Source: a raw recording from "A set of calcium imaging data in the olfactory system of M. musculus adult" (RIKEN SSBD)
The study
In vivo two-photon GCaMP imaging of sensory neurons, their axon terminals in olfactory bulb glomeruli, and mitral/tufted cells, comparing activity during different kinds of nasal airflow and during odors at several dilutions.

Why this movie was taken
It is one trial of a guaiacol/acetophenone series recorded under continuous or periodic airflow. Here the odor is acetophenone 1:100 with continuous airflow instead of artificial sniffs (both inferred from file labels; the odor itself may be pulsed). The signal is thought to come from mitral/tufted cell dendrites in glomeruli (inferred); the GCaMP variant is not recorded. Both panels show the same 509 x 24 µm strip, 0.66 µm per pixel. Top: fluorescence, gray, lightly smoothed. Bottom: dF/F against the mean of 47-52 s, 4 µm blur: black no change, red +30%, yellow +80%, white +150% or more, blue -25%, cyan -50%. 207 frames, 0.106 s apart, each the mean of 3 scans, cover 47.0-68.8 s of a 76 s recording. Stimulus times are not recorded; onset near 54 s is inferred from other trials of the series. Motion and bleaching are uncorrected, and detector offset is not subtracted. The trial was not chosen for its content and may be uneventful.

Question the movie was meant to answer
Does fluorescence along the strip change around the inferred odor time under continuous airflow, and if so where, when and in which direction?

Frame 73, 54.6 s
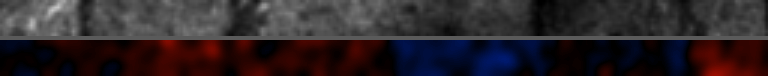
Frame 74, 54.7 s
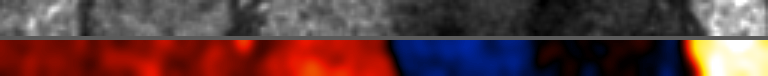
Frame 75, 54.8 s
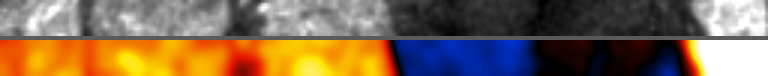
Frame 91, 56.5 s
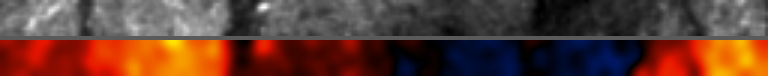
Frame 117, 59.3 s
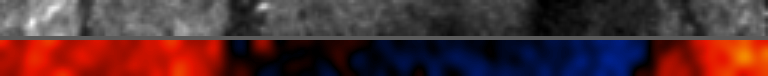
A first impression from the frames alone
Pulse-locked dips keep their depth while the excited neighbours lose most of their response. Seen: the block falls to about -15% at 54.8 s and still to about -14% at 59.7 and 60.3 s. Meanwhile the last glomerulus drops from beyond 150% to about 31% at its peaks, and the tufts just across the border fall from nearly 100% to about zero. Most of each late dip comes about 0.1 s before the main surge, and the first low begins by 54.6 s. Inference: inhibition proportional to the excitation of these neighbours should have shrunk. The dip is more likely set by a small airflow change with each odor pulse, by direct suppression of this block's sensory neurons, by inhibition that saturates, or by the less adapting middle glomerulus. A floor, where all ongoing activity is already lost, could also fix the depth.

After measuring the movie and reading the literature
Odor-locked dips stay deep while neighbours fade
In one patch of a mouse olfactory bulb the signal fell below rest on all ten odor pulses counted in each of two trials and ended just as low while neighbouring patches' peaks faded, but this is largely because the patch's average level sank while its swings shrank slightly, about as much as those of most neighbours.

What could not be tested comes first: no blank air pulses, pressure trace, sensory-terminal images or raw scans exist here, so the cause of these dips is inference. All counts come from one strip, presumably one animal.

The dips are real. The block between the oblique border and the wide dark gap falls below rest on 10 of 10 odor cycles, to -9 to -15%, and the last six are all at -14%. Meanwhile the last glomerulus's peaks fall from above the display ceiling to 34% and the bordering tufts from 98% to about zero. The one replicate, trial 73, gives 10 of 10 troughs at -12 to -17%. Pre-odor noise is 2.5%. Blurring and averaging cannot make a dip below baseline out of neighbours' rises, the dip fills the block's interior, and the adjacent gap barely pulses.

The contrast drawn from them is overstated. A constant trough is not a constant dip: the block's mean sinks through the odor, as do the dim zone and dark gap, while the phasic part shrinks to 0.88 of its early size (0.87 in trial 73). Left and middle glomeruli shrink to 0.75-0.85, the same within error. Only 2 of 8 comparisons, the last glomerulus here and the tufts in trial 73, show a neighbour clearly fading faster. Depth below the local mean tends to shrink with neighbours' peaks (1 of 8 tests significant), although trough level itself deepens as they fade. That second fact counts against simple proportional inhibition unless the slow sinking has a separate cause.

The latency argument weakens. Troughs come about 0.1 s before the left and last peaks, close to one frame, but coincide with the middle peak. At onset the last glomerulus rises at or before the block's first dip in 2 of 2 trials.

Among the reader's alternatives, the middle glomerulus alone fails: after odor it stays near +45% here with no dip. A fluorescence floor is unlikely, since the block reaches 4-6% lower in the periodic odor trial by four references. Airflow change is weakened, since guaiacol excites the block in 1 of 1 continuous trial, but it stands until blanks are given. Network suppression and direct suppression of the block's own sensory neurons both remain. The block's airflow rhythm of about +/-20% without odor shows activity to lose.

The nearest opened paper, PMC11908152, shows MT suppression rising sigmoidally with excitation; PMC8578712 favours a circuit origin and PMC8059884 reduced input. What is left as new is a small pulse-by-pulse case, and the probable source paper, unread, may contain it.

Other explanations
1. Direct odor suppression of this block's sensory neurons (about 28%). For: strong ongoing airflow-driven activity to lose (about +/-20%, trials 75 and 79); odor-specific sign; nearly steady phasic size; MT suppression usually comes with reduced glutamate input (PMC8059884). Against: no terminals imaged; the shared sinking of the dim zone is not explained.
2. Small airflow change with each odor pulse (about 15%). For: the block is the most airflow-locked territory measured, and the pulse period equals the sniff period. Against: net excitation with guaiacol (1 of 1 continuous trial); airflow moves the measured territories nearly together (peaks within about 0.06 s of the block) and modulates the dark gap by 4.8%, but by at most 1.8% here. Blank pulses needed.
3. Middle glomerulus as sole driver (about 5%): phase fits; persists after odor without a dip in 2 of 2 trials.
4. Floor as sole cause (about 5%). With four reference territories in turn, the block's lowest level under odor is 4-6% lower in trial 75 than here. The normalisation relies on a fitted contrast offset. A rate floor within a short pulse, blurred by indicator decay, is not excluded.
5. Motion, bleed-through, undershoot (about 2%): see processing notes.

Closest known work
Nearest: PMC11908152 (opened): two-photon imaging of MT glomeruli, acetophenone among the odors; suppression grows with excitation across concentrations, sigmoid fit. Same: suppressed beside excited glomeruli. Differs: varies concentration, awake, no pulse-by-pulse comparison under continuous flow in the passages read.
PMC8059884 (opened): MT glutamate and calcium over repeated inhalations; suppression mostly matched by reduced glutamate. Differs: no dip depth against neighbours' adaptation in the passages read.
PMC8578712 (opened): suppression survives GABA-B block, lost with APV+NBQX.
PMC7335155 (opened): sensory-neuron antagonism, inhibitory responses seen in glomeruli. PMC13116878 (opened): airflow-driven basal activity.
PMC8127944, PMC3610170 (opened): no match in the passages read. PMC6367436: abstract only.
Left as new: only that trough level holds across odor pulses while neighbours' peaks fade, in one strip of one animal.

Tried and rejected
Positive scaling of trough level with imaged neighbours: not found. Constant phasic dip: not supported, ratio 0.88+/-0.06 and 0.87+/-0.05. Dip leading all excitation at onset: fails in 2 of 2 trials. Early low at 54.6 s: within noise. Middle glomerulus alone: fails after odor in 2 of 2 trials. Fluorescence floor: lower in trial 75 with 4 of 4 references. Early +10-13% of the middle glomerulus at 54.4-54.5 s: absent in trial 73, not used. Not possible: latency at the scan rate (files are 3-scan means), blank pulses, pressure, terminals.

